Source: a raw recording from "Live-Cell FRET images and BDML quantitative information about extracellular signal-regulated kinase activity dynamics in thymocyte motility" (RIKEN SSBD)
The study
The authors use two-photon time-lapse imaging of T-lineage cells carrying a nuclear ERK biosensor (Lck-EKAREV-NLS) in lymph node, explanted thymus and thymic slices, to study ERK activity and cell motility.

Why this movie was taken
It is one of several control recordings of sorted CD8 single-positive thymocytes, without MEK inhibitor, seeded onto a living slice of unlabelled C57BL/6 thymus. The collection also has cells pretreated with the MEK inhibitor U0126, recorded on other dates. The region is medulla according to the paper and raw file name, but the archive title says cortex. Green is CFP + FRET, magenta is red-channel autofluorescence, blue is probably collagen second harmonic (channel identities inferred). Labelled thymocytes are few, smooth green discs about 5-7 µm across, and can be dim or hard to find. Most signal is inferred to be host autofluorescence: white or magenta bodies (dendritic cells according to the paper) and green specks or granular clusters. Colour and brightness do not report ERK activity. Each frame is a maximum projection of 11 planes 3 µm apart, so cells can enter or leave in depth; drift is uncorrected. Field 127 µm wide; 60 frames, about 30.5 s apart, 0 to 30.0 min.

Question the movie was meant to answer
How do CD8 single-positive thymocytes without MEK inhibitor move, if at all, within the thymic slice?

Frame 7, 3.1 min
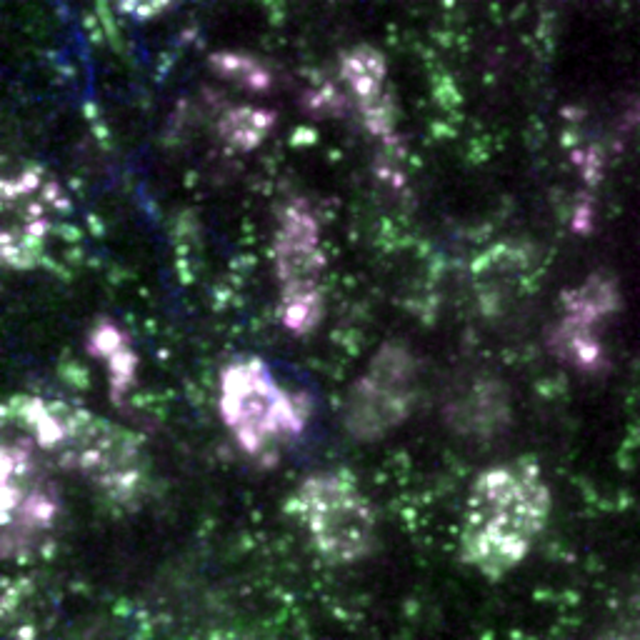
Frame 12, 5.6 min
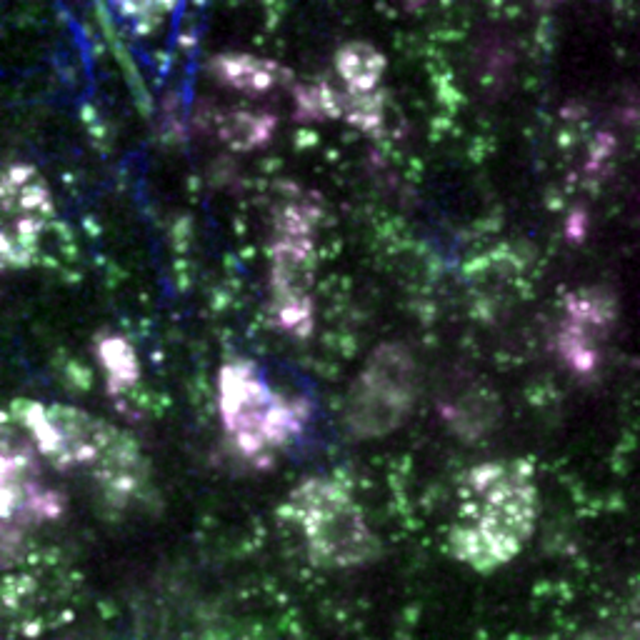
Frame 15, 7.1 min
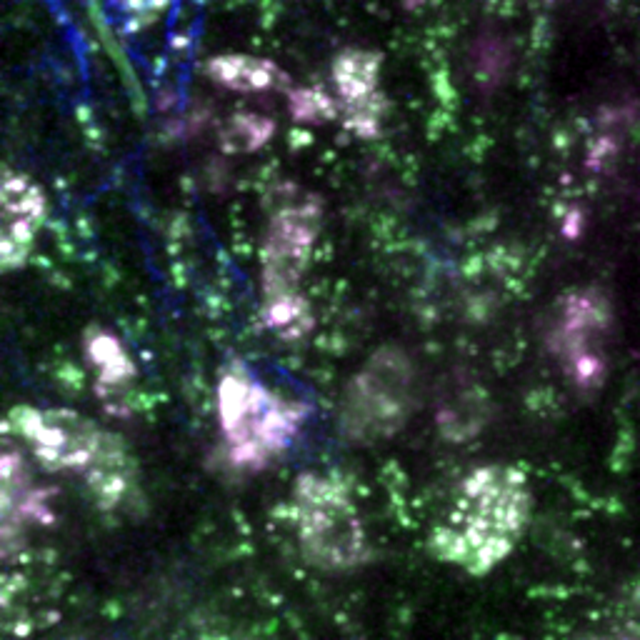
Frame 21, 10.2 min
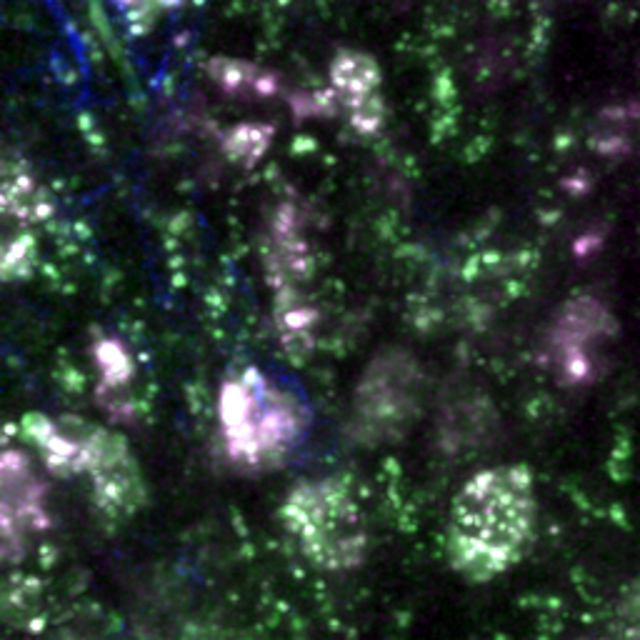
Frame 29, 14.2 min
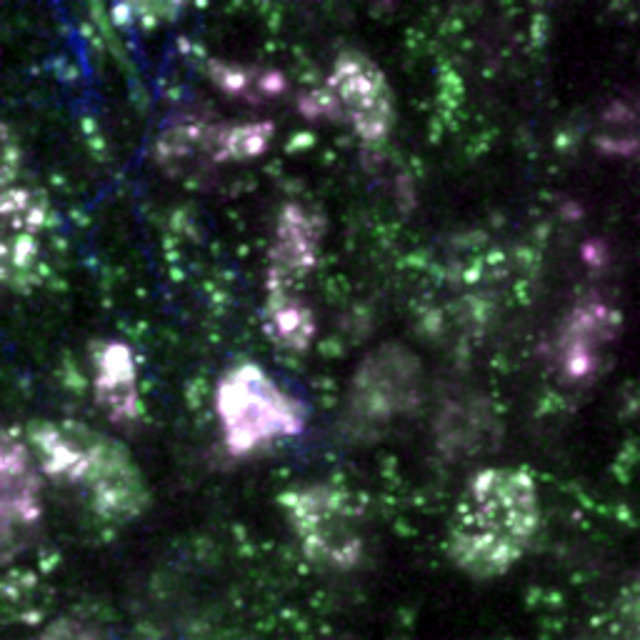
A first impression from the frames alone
One granule travels about 19-20 µm, nearly one way, into the flank of a compacting cell. Seen: the lowest granule of a breaking chain moves toward the elongated cell for almost the whole 30 min. A granular link is visible at about 15-18 min, and the granule then runs along the cell's flank. The cell's other bright end granule shifts several µm away from it, and the separation of the two falls from about 30 to about 14 µm. The mean rate of about 0.6 µm/min is well below typical motor-driven lysosome runs (established), while other granules here hop and return. Inference: a long process is being reeled in with cargo at its tip, or a small cell or debris is being gathered in.

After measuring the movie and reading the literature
A bright granule moves along a neighbouring cell
In a living mouse thymus slice, one glowing granule, probably cell waste, came loose from a string of granules and moved about 19 µm in 30 minutes to the side of a neighbouring host cell; what moved it could not be determined.

The decisive tests, a membrane label and the original z-stacks, cannot be run here, and the one mechanical test that could be run did not support pulling: the granule's steps do not follow the cell's edge (correlations -0.02, n=10, and -0.49, n=14). What follows concerns one granule beside one cell, in one of five movies.

The movie was made to follow labelled CD8 thymocytes, but this event lies in the host slice. At the right border, the lowest granule of a granular chain travels toward, then beside, an elongated autofluorescent cell. The source paper calls such bodies dendritic cells; here their identity is inferred.

The travel is real. Tracking from either end of the movie gives essentially one path. Drift-corrected displacement is about 19-20 µm in 30 min (18.7-21.3 µm across four references), directness about 0.75; distance to the cell's far end granule falls from 29 to 15 µm. Drift is under 3 µm.

The story needs changing. Motion is about 0.5-0.6 µm/min for 15 min, 0.2 during a near stall, then 1.1. The brightest route to the chain above decays from 93 grey levels to background by frames 26-30; the route to the lower cell is near background until about frame 28, then about 60 from frame 31. Focus proxies do not change at that time. The cell visibly extends upward at about frames 30-41, but an abrupt edge jump is a threshold effect, and the green link is weak until the later refocus. Joining at this brightness is common among granules in this field, and my chance control was biased by selection. Overlap in the maximum projection could produce the link. Late frames show a dark gap; uptake is not seen, and the cell does not compact throughout.

A phagocyte process carrying or pulling a stranded residual body is the leading reading at about 50%; the lower cell's responsibility is about 35%. An independently crawling thin cell is about 30%, although no body-sized halo is seen. Speed does not decide: lysosomes in skin T-cell dendrites have a median of 0.84 µm/min.

Four other movies gave no clear second case in a weak screen. The passages read in the source paper do not discuss it. Cargo captured at branch tips and carried inward is established in microglia; the only thing left as new is a single unlabelled thymic example whose mechanism is untested.

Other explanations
1. The granule was always in a long dim process of the lower cell that is retracting (first reader's version): 25%, inside the 50%. For: movement toward the cell from the start. Against: no red signal above background on the route for about 14 min; near stall as the link appears. Granule-free cytoplasm would be invisible, so not excluded.

2. The granule belongs to an independently crawling thin or small unlabelled cell passing by: 30%. For: no step-by-step coupling to the other cell, faint halo and changing doublet shape at frames 20-30, dark gap at the end. Against: red signal falls to half within about 1.4 µm with no body-sized plateau.

3. Motor-driven transport inside one process: 10%. For: lysosomes in skin T-cell dendrites have median 0.84 µm/min, quartiles 0.35-2.04 (PMC6023976), so 0.6 µm/min does not exclude it, contrary to the first reader. Against: a large body moving for 30 min.

4. The travel is an artefact of drift, focus or identity swap: 5%. Separately, the link could be projection overlap of objects at different depths: about 35%, untestable here.

5. Tissue flow other than the drift measured: 5%. Patches nearby give 18.7 µm, so it would have to be very local.

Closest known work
Nearest opened: PMC9674339 (passages). Zebrafish microglia form phagosomes at the tips of branches about 20 µm long and transport them to the cell body; thick branches retract at 3.61 µm/min. Same: extension, cargo, inward movement, distance. Different: membrane-labelled, brain, known apoptotic cargo, about 3-6 times faster, ends inside the cell. Left as new here: only an unlabelled single example in mouse thymus, without proof of contact or uptake.

PMC6023976 (passages): bidirectional granule traffic in epidermal T-cell dendrites. Same speed class; different cell.

PMC3660248 (passages): two-photon thymic slices, thymocytes dying in contact with LysM-GFP phagocytes. Same tissue; cargo is whole labelled thymocytes.

PMC6746390 (abstract only): spores passed from neutrophils to macrophages by tethering in zebrafish. Same idea of handover; different cells, cargo and organism.

PMC10624656 (abstract only): lipofuscin-like autofluorescence in microglial lysosomes; supports the likely nature of the granule.

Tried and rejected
- Automated red-granule tracking in 5 movies (a check failed at its threshold; a check worked) recovered only frames 26-54 of this granule (8.6 µm). Top tracks elsewhere reached 9-13 µm, but the two inspected were swaps or cell movement. 'Longest in the dataset' is not established.
- Chance control for the link: 237 granule-body pairs at 2-13 µm gap gave a maximum of 59, but pairs joined at level 60 were excluded by selection, so this control cannot support the link. Without that selection, 78% of 1,057 bright peaks lie in a component larger than 60 µm² at level 57, so such joining is common (mostly, presumably, granules in their own cells).
- The abrupt 5 µm edge advance claimed from a check is withdrawn.
- Colour change of the granule near frame 42 coincides with refocus; not interpreted.
- Whole-movie compaction and engulfment are rejected.

